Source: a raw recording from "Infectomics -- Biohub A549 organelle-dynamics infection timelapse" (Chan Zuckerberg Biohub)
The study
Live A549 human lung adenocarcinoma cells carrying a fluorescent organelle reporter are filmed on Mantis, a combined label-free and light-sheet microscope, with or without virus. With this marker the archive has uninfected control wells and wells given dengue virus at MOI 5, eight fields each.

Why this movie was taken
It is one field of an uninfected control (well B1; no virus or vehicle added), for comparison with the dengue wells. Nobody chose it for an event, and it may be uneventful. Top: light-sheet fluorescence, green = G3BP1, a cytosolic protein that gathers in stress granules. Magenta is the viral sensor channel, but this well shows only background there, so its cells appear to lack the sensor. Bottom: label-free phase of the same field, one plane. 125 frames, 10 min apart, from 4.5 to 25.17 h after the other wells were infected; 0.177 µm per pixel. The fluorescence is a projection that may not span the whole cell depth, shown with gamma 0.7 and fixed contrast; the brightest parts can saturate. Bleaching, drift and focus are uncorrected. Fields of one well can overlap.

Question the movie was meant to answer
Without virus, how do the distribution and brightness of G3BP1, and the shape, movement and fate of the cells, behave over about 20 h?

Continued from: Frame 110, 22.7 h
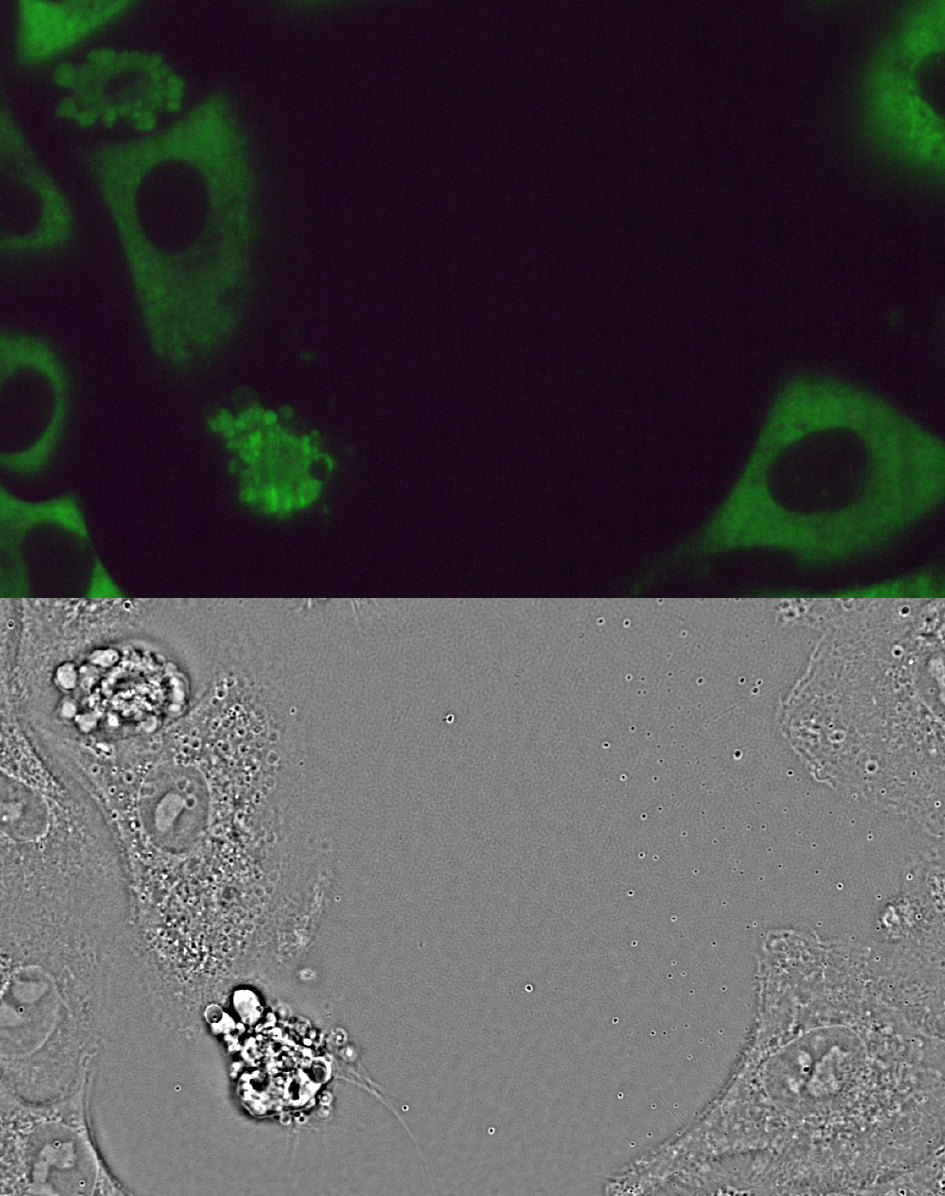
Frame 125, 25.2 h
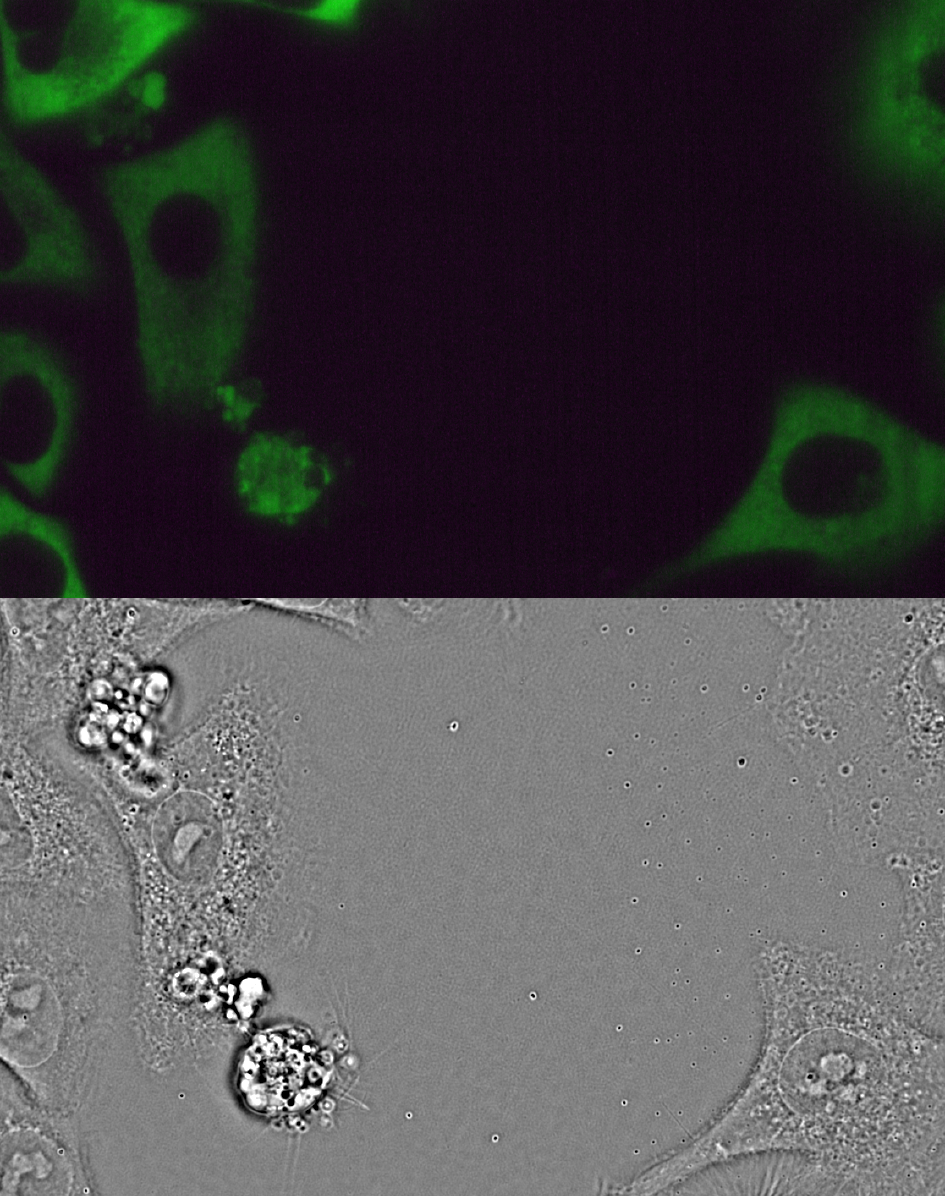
The contracted cell fails late and abruptly. Through 24.3 h it keeps a ring of blebs around a G3BP1-poor centre. Ten minutes later the ring is gone: the body is smooth, thin-rimmed and poor in G3BP1, and cytosol has been squeezed into one large lobe. By 24.7 h nearly all of its G3BP1 signal has left the body except for a few blebs, and phase shows a clumped centre; by 24.8-25.0 h it breaks into large blebs, and at 25.2 h it is a vesicle cluster with one bright lobe. This sequence is what apoptotic contraction and breakup, with some leakage, would produce, although no death marker reports it. The G3BP1-rich neighbour advances against it, so part of the signal loss could be lifting out of the light sheet.

The rounded cell pinches off its upper blebs: they spread toward the large cell from 23.2 h, hang by a narrow neck by 23.8-24.3 h, then lie on its lower end, dimming, like apoptotic bodies. No uptake is visible. The remaining body is a compact, G3BP1-retaining sphere, so complete lysis remains unproven.

The tapered cell stays put, and the upper-right neighbour stops advancing, weakening my "colonising" reading. To the end, spread cells keep G3BP1 dispersed without obvious stress granules, so neither the one mitosis nor nearby cell failure visibly triggered them.

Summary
G3BP1 stays dispersed in the cytosol while translation runs normally, and condenses with released mRNA into stress granules when translation stalls. In these uninfected A549 cells it remained dispersed and nucleus-excluded from 4.5 to 25.2 h, with no obvious granules. Exclusion in spread cells broke only at the left-edge cell's mitosis: G3BP1 entered the former nuclear space by 9.2 h, anaphase followed by 9.3 h, two daughters stood apart by 9.7 h, and G3BP1-poor nuclei enlarged through 10.3 h. Spread cells repeatedly built lamellae and ruffles with little net travel. The tapered cell ruffled at 8.2, 10.8 and 15.3 h; its nucleus withdrew about 12 µm from the gap between 8.5 and 12.7 h, returned about 20 µm by 20.0 h, then stopped. A neighbour occupied the upper-right edge of the gap from about 19 h. Two poorly spread cells blebbed throughout. The rounded one moved a large G3BP1-filled lobe round its body, drew it in by 18.0 h, then pinched off a bleb cluster after 23.2 h. The contracted one kept a nucleus until late, then lost its bleb ring and collapsed between 24.3 and 24.7 h, probably by apoptosis.

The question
The movie answers partly. For distribution it is fairly clear: 4.5, 8.2, 11.3, 16.2 and 25.2 h all show dispersed, nucleus-excluded G3BP1 in spread cells. Granules about 0.9 µm wide and twice as bright as the cytosol would mostly be noticed in the tapered cell but often missed in the dimmer large cell, and 16.8 h is too dim to judge. Brightness is not answered well. Perinuclear G3BP1 fell by about 45% in both the tapered and the large cell, a shared fade that fits bleaching, with fast, reversible focus swings on top; protein loss cannot be excluded. Shape and movement are clear for these few cells: unstable protrusions, reversible nuclear movement and little net travel. Fate is partial: one division (9.0–10.3 h) and two failing cells, neither proven dead. One field cannot give control rates of division or death.

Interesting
1. The rounded cell holds G3BP1 in a blebbing body for 20 h, trailing fibres, while a lobe travels round it past blebs that stay in place (5.3–5.7 and 16.0–16.2 h). Ordinary blebs retract in 1–2 minutes (PMC4632591). It may be stalled between detachment and death, or be a dying cell that is slow to leak. Lobe movement is fairly sure and viability is not: its mean G3BP1 signal falls by about two-thirds, more than in the spread cells, so some leakage is possible. Annexin V, a caspase-3 reporter and a membrane-impermeant DNA dye would separate these, and blebbistatin would test contractility.

2. The large cell's many perinuclear vesicles become smaller and less distinct by 25.2 h, its spread area narrows, and G3BP1-excluding voids match phase patches at 11.3 h. It may be consuming lipid droplets or remodelling lysosomes. The change is moderately sure, since one phase plane could exaggerate it; the cause is a guess. BODIPY and LysoTracker with z-stacks would test it.

3. G3BP1 marks nuclear envelope breakdown and re-formation, with anaphase within about 20 minutes of breakdown. The timing is fairly sure, but from one cell. A histone or lamin reporter at one-minute intervals, across many divisions, would show whether it is a reliable mitotic clock and whether dengue alters it.

